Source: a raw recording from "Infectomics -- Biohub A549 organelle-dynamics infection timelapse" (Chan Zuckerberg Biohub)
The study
Live A549 human lung adenocarcinoma cells carrying fluorescent reporters are imaged in 3D over time on Mantis, a combined label-free and light-sheet microscope, to collect organelle dynamics with and without virus. With this marker, 45 fields in five wells received dengue virus and 9 fields in one well were uninfected controls.

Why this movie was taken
It is one of the dengue fields (MOI 5), not chosen for what it shows. Left panel: green is TOMM20 (mitochondria), magenta is pAL40, a viral infection reporter. From general knowledge, not the record, such sensors are anchored in the endoplasmic reticulum and move into the nucleus once cut by the viral protease. Right panel: label-free phase, same field, one plane. 67 frames, 30 min apart, 4 to 37 h after infection, taking the archive's 'hours post perturbation' as the first frame; 0.227 µm per pixel. Fluorescence is a projection that may not span the whole cell depth, at gamma 0.7 and fixed contrast; the brightest parts can saturate. No correction for bleaching, drift or focus was added. Fields of one well may overlap, so they are not independent replicates.

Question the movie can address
Do reporter location, mitochondria and cell shape or number change over time, and do cells differ from one another?

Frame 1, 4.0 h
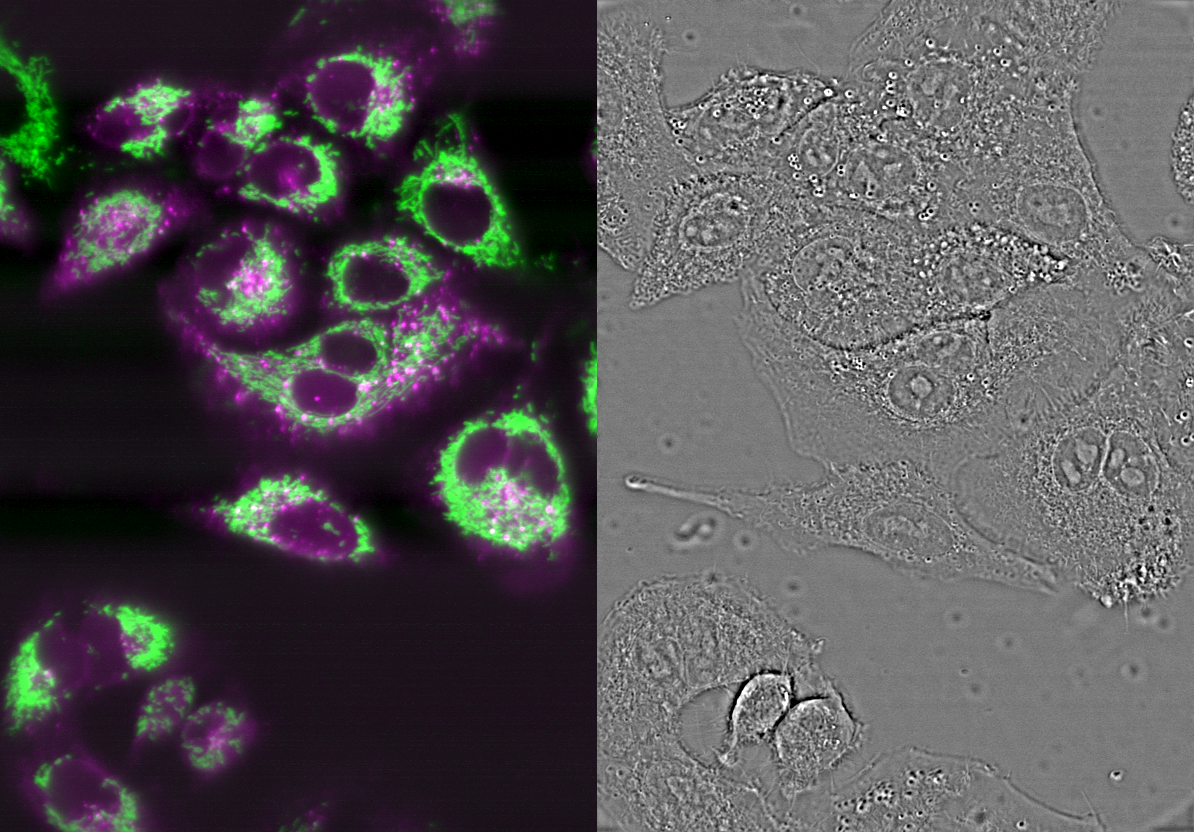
These A549 lung epithelial cells carry two reporters: TOMM20, an import receptor that marks the mitochondrial outer membrane, and pAL40, which reports infection. From other work, dengue enters by endocytosis and releases its RNA from acidified endosomes. The RNA is translated at the ER into a polyprotein, cut partly by the viral NS2B-NS3 protease. If pAL40 works like similar sensors, that protease frees it to enter the nucleus, so relocation would report viral translation rather than entry. Dengue has also been reported both to elongate mitochondria and to cleave mitofusins, so either network change is plausible.

At 4 h, no cell shows clear nuclear accumulation. pAL40 sits in cytoplasmic haze and perinuclear puncta, while most nuclei remain dark. The faint signal over some nuclei could be uncut sensor above or below them in the projection. The puncta are not the plain reticulum expected of ER, and may be sensor in lysosomes or aggregates.

Mitochondria form dense perinuclear networks, with long filaments in the central cells. Most cells are spread, with intact nuclei and nucleoli; one contains two apposed nuclei. Two small, rounded neighbours may be recent daughters or poorly attached cells. Reporter level and mitochondrial layout already differ between cells, so each needs its own baseline.

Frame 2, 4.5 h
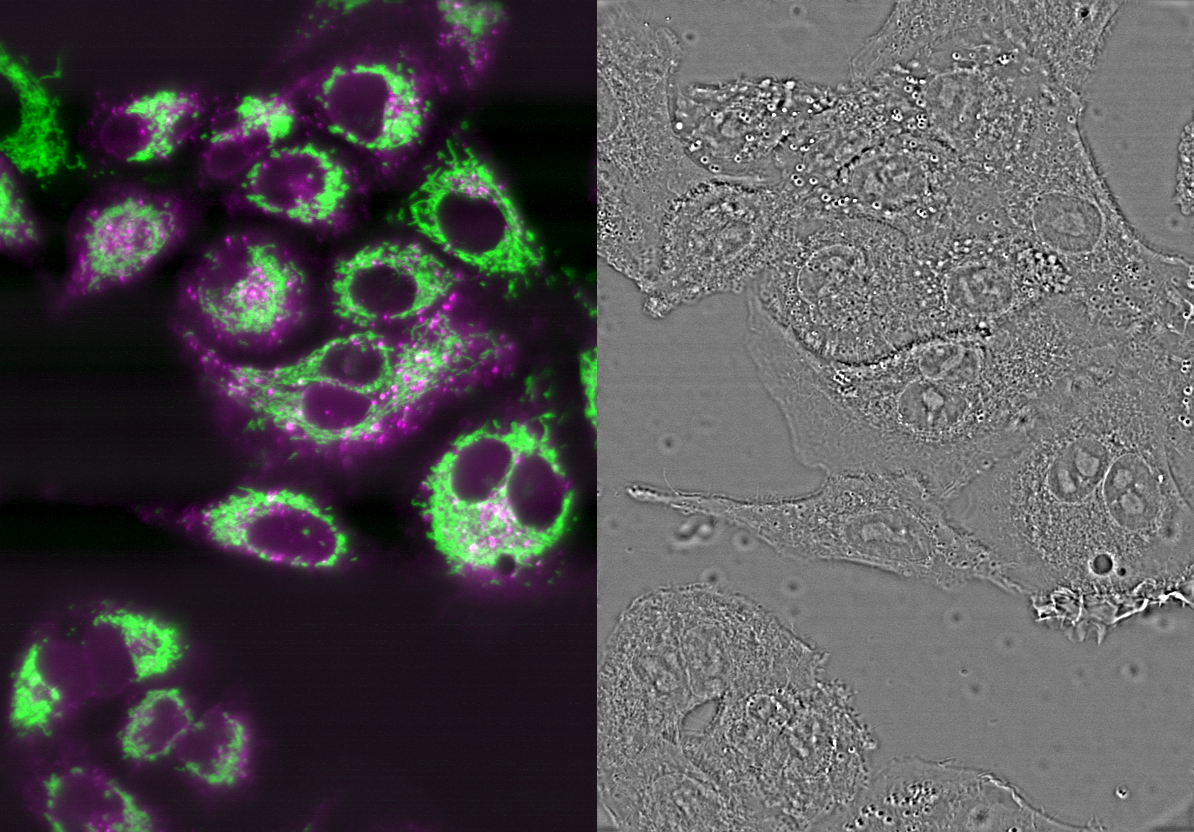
The two small, rounded neighbours have flattened within 30 minutes. They have lost their bright phase edges, and TOMM20 now rings a dark nucleus in each instead of lying scattered across a compact body. Mitochondria spreading around paired, similar-sized nuclei favour daughters re-adhering after division over failing cells, although the division itself came before the movie.

The cell with two apposed nuclei is active at its free margin, where folded ruffles have grown. Just inside, a round body about 4 µm wide has appeared that excludes both reporters, so it is probably a fluid vacuole. Macropinocytosis from the ruffles could form it, but nothing here ties it to dengue.

pAL40 still shows no convincing nuclear accumulation; its puncta have only shifted within the cytoplasm. Viral protease activity therefore remains below what this sensor reveals. Mitochondria rearrange locally, but the central cell keeps its long filaments, with no general fragmentation. That cell also seems to hold two nuclei in one cytoplasm, so the earlier note probably undercounted binucleate cells.

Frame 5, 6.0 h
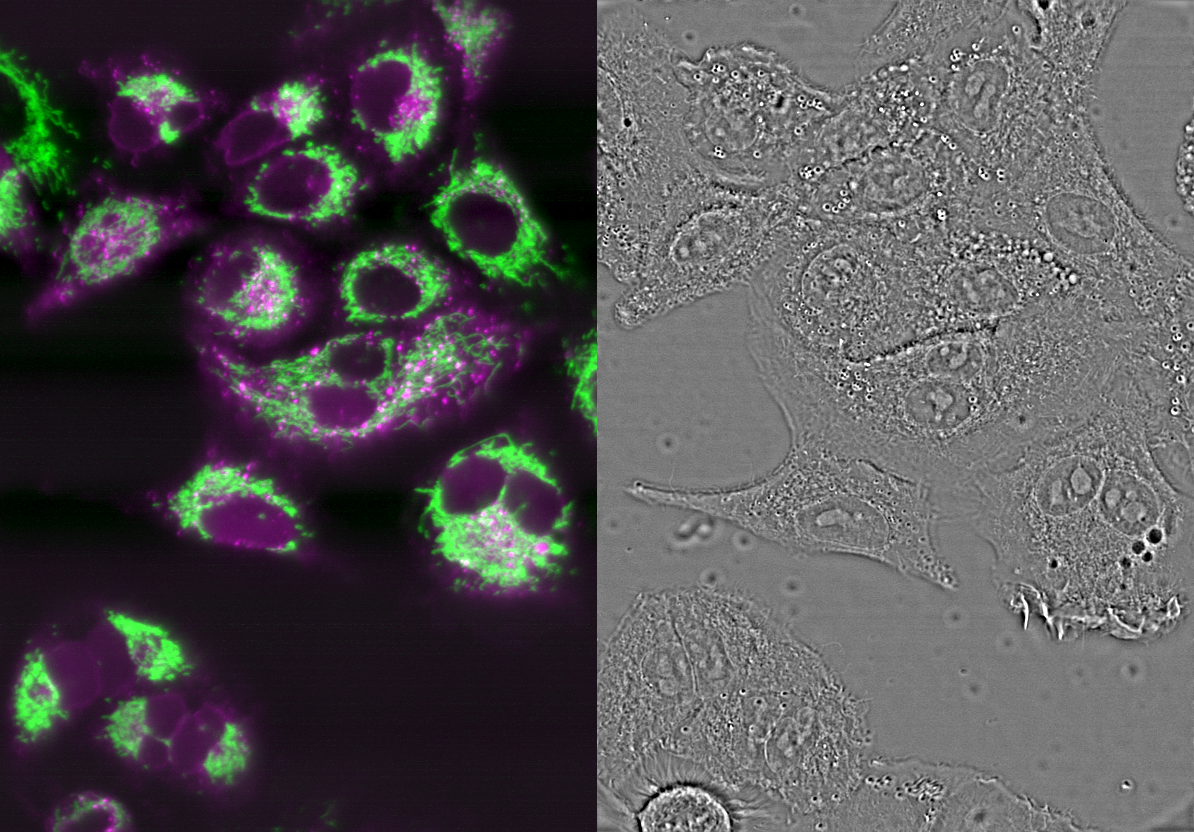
The cell at the lower edge has rounded up within the last half hour, leaving radial retraction fibres still attached to the substrate. Its thick, compact body suggests mitotic entry, though no chromosomes are visible and detachment or death remains possible. The presumed daughters next to it have moved their mitochondria from rings into caps on the outer sides of their apposed nuclei, an arrangement resembling the neighbouring pair.

The binucleate cell's ruffles subsided and then regrew, and several vacuoles now lie near one nucleus. This repetition strengthens macropinocytosis as the probable source. The spindle-shaped neighbour has pulled its end away from this cell, opening a gap between them.

pAL40 outlines one upper nucleus, consistent with sensor in the nuclear envelope, which is continuous with the ER. Nuclear haze looks slightly stronger in the spindle-shaped and binucleate cells, but projection or focus could explain it, so viral cleavage is not established. The central cell keeps long mitochondrial filaments.

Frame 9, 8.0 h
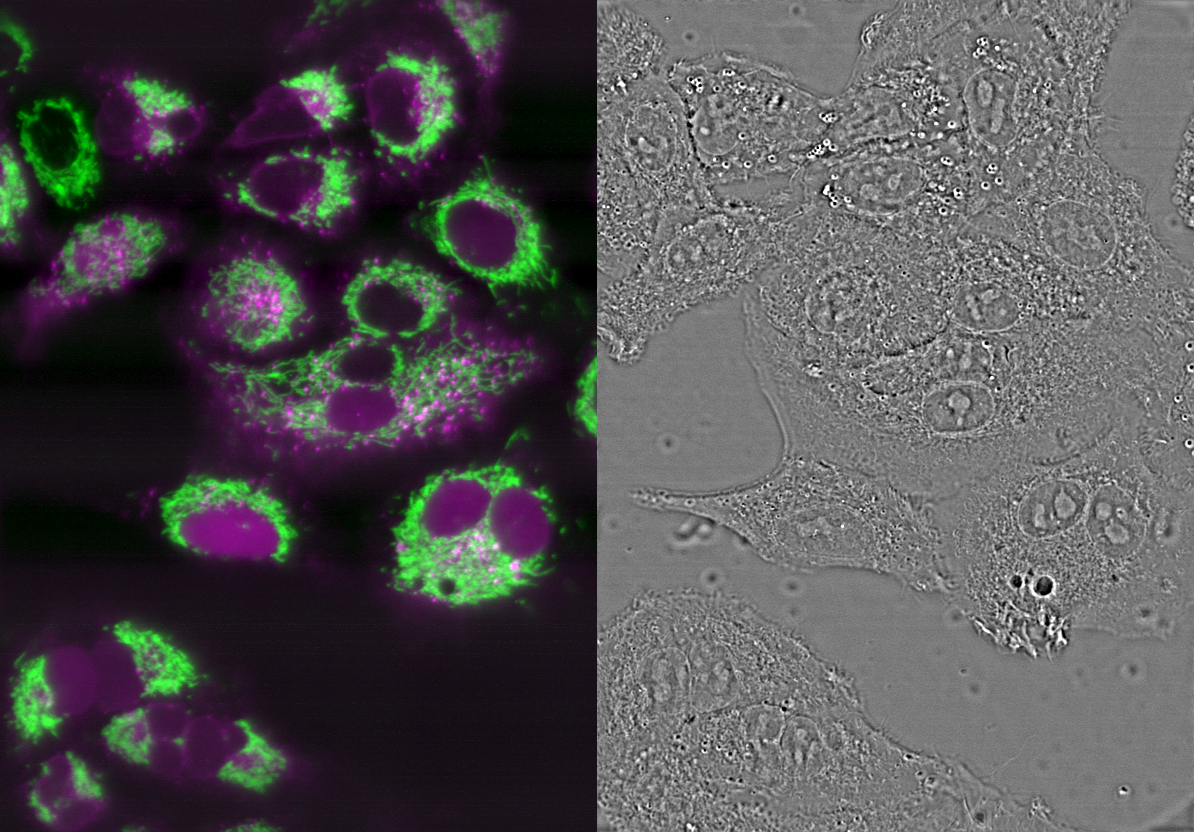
Several cells are now accumulating pAL40 inside their nuclei. The rise is clearest in the spindle-shaped cell, and more modest but together in both nuclei of the binucleate cell, as expected if freed sensor enters from a shared cytoplasm. The upper-right nucleus also brightens above its weakly labelled cytoplasm by 8 h, and one lower-left nucleus begins to rise. The sustained rise, while a nearby nucleus stays dark, argues against the projection or focus explanation. Viral protease cutting the sensor, and so early viral translation, is the probable cause; in uninfected fields of the same experiment nuclei stay darker than the cytoplasm around them.

The central cell's lower nucleus has gained haze while its apposed upper nucleus remains dark. This mismatch weakens the earlier reading of one binucleate cell; these may be two overlapping cells.

The infection signal is not yet accompanied by rounding or mitochondrial collapse: the spindle-shaped and binucleate cells keep dense networks. The rounded lower-edge cell re-spread within 30 minutes, with a second TOMM20-ringed body beside it at the field edge at 6.5 h, so it probably divided and one daughter left view.

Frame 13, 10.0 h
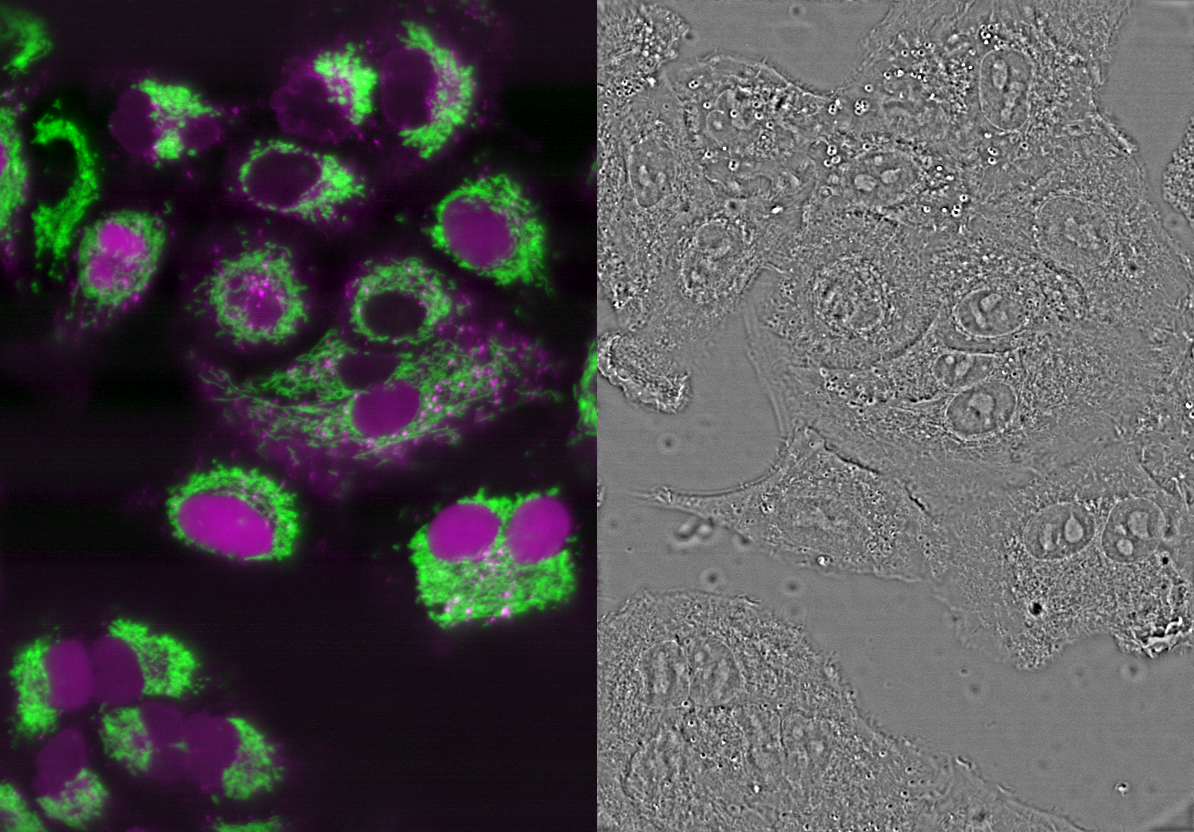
PAL40 is moving into the nuclei of more cells, as expected if viral protease is now freeing the sensor across much of the field. Both nuclei of the binucleate cell brighten steadily to nearly match the spindle-shaped cell, while sensor in their cytoplasm thins, which favours relocation over extra synthesis. Nuclear signal also climbs in the lower central cell and several lower-edge cells. The small cell at the left of the group gains bright nuclear patches.

The central ring-shaped network still surrounds a dark nucleus, so infection or its timing probably differs between cells. The cell at upper left has almost no pAL40, so its dark nucleus is uninformative. The upper central nucleus also stays dark beside a puncta-poor mitochondrial bundle, within its own phase outline, further supporting two overlapping cells.

Mitochondria remain filamentous or densely networked in the cells with nuclear sensor, so relocation precedes any visible collapse. Ruffling in the binucleate cell stops and restarts, and its large vacuole disappears.

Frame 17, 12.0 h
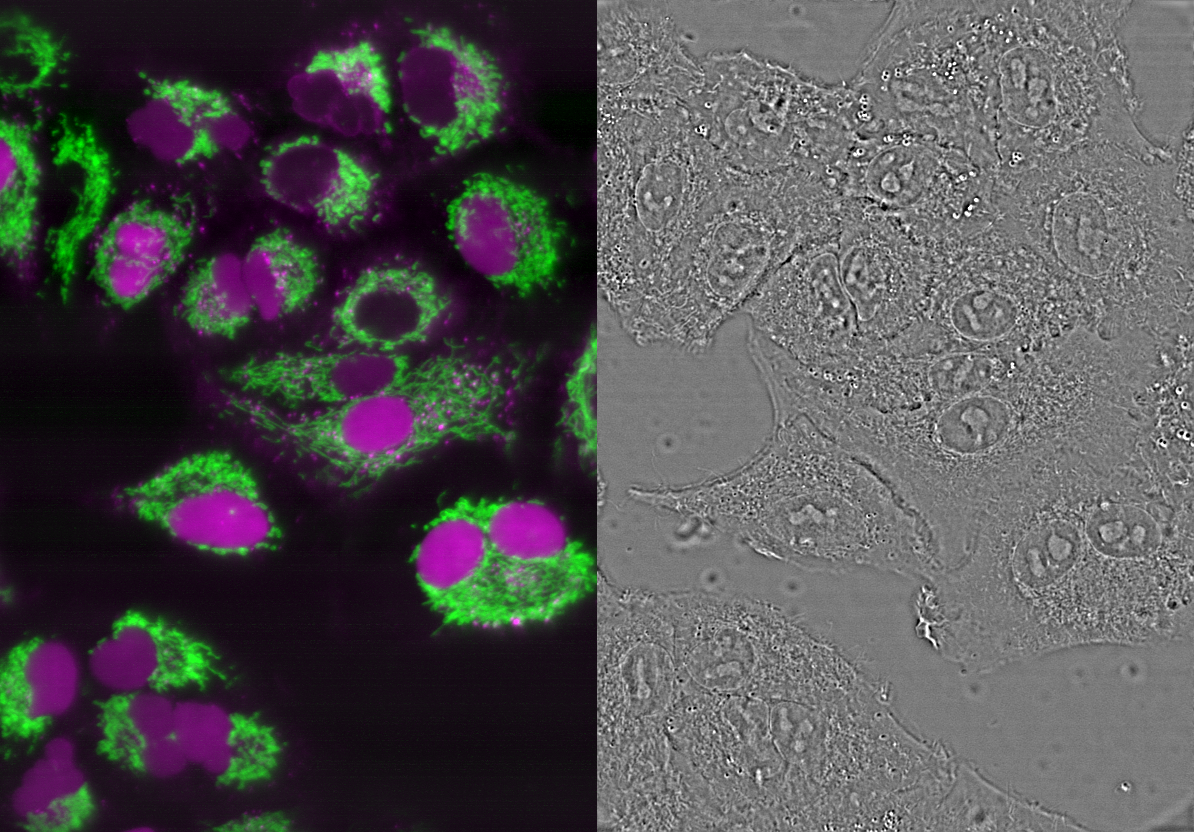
A cell beside the central ring-shaped network completes division while reporting probable infection. It is fully rounded by 10.5 h, two daughters stand apart by 11.0 h, and they flatten against each other by 12.0 h. Its mitochondria scatter as short elements through the rounded cell, then pass to both daughters. pAL40 spreads through the mitotic cell, then fills the reforming nuclei, probably as nuclear import resumes. The mother already had hazy nuclear signal, so early infection apparently does not block division, and the daughters' signal need not mean new cleavage.

The lower central nucleus brightens strongly while its upper neighbour gains only modest signal. This gap, unlike the matched nuclei of the binucleate cell, still favours two cells. The ring-shaped cell's nucleus remains dark although its cytoplasm holds about as much pAL40 as the upper central and upper-right cells held before their nuclei filled. Low reporter expression therefore does not readily explain it; absent, delayed or restricted infection is more likely.

The spindle-shaped cell's mitochondria shift to one side of its nucleus without collapsing, while the binucleate cell keeps its dense network and ruffles transiently again.

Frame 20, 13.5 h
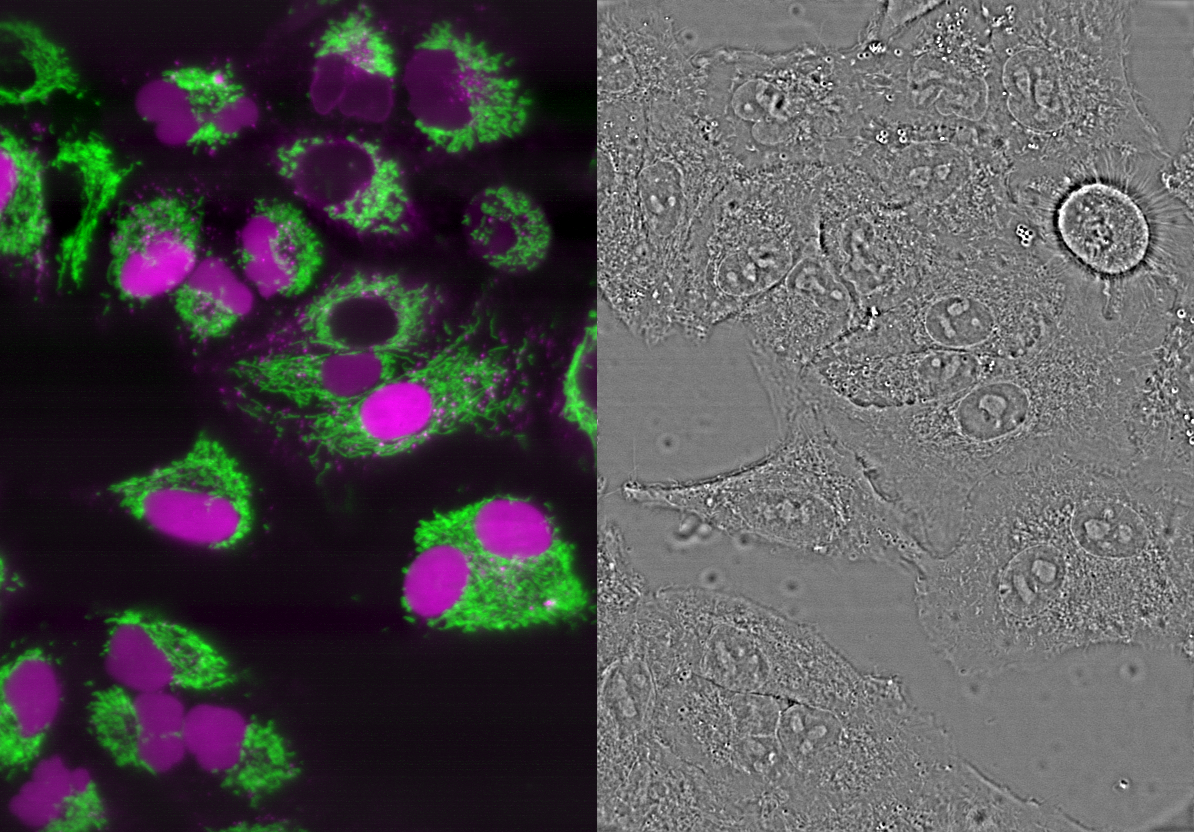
The upper-right cell rounds up between 13.0 and 13.5 h, probably entering mitosis. It keeps radial retraction fibres on the substrate, and its mitochondria become a ring of short elements, as in the earlier dividing cell. Its nuclear pAL40 dims abruptly, as expected if envelope breakdown lets the sensor spread. But TOMM20 dims too, so the taller cell may partly leave the imaged depth, and early death is not excluded.

The earlier daughters pull their nuclei apart by 13.0 h along a ruffled boundary. Both keep nuclear sensor, more strongly in the right one.

pAL40 keeps rising in the lower central nucleus, and mitochondria shifting off the left cell's nucleus expose strong signal. Its earlier "patches" were therefore probably overlying mitochondria. The ring-shaped cell's nucleus stays dark while its network spreads into longer filaments. The binucleate cell's nuclei separate with mitochondria between them and no boundary, supporting one shared cytoplasm. Strong nuclear reporter still coexists with intact networks.

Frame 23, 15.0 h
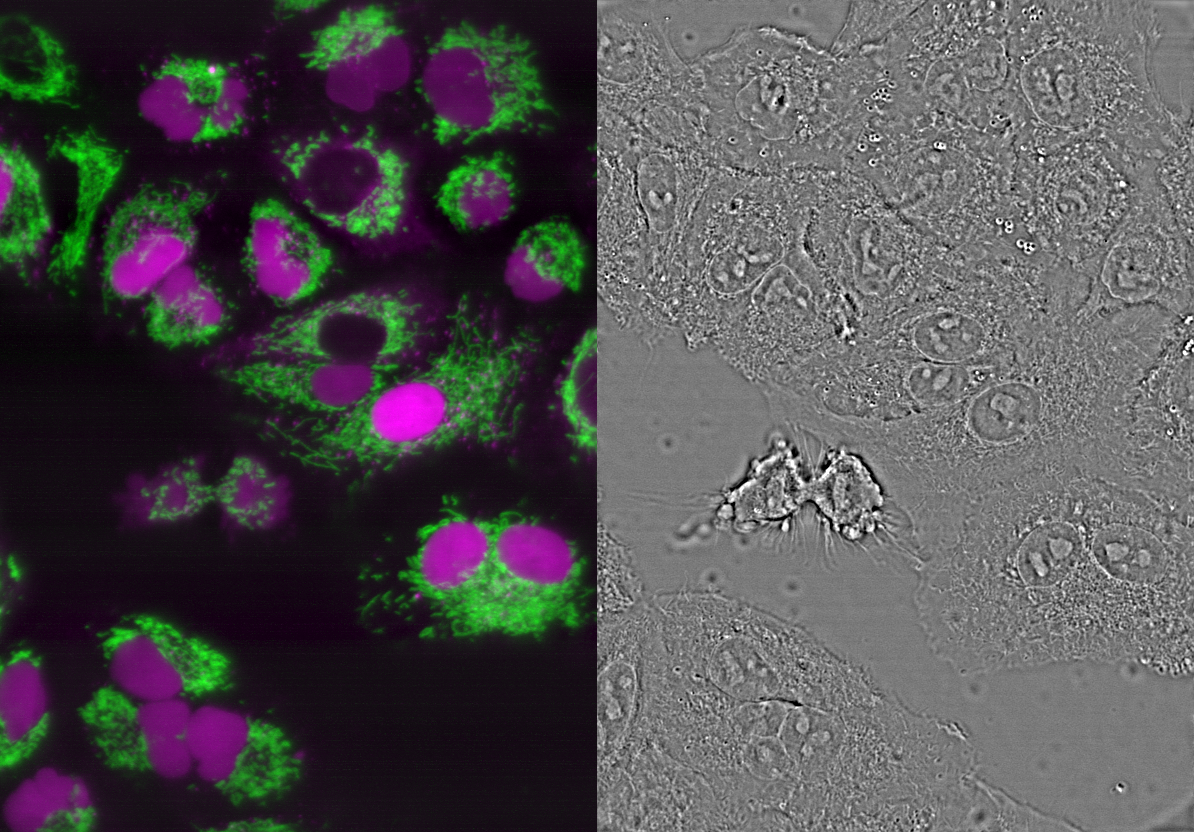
Two cells with nuclear pAL40 go through division, so this stage of probable infection still permits mitosis. The upper-right cell has become two bodies by 14.0 h, and both have flattened with refilled nuclei and dense TOMM20 networks by 15.0 h. This settles the earlier doubt in favour of mitosis over early death.

The spindle-shaped cell still has a sharp nuclear signal at 14.0 h. By 14.5 h its nucleus has disappeared in phase, pAL40 fills the cell out to its tips, and its mitochondria are short, scattered elements. It is still angular, so envelope breakdown precedes any full rounding seen here. By 15.0 h it is in cytokinesis, with two blebbing halves joined by a narrow bridge containing TOMM20 signal. Sensor spreading so evenly fits a soluble, cleaved fragment released as the envelope opens; the dimming is probably mostly dilution rather than lost infection.

The binucleate cell's nuclei move side by side without dividing, while the ring-shaped cell's nucleus remains dark.

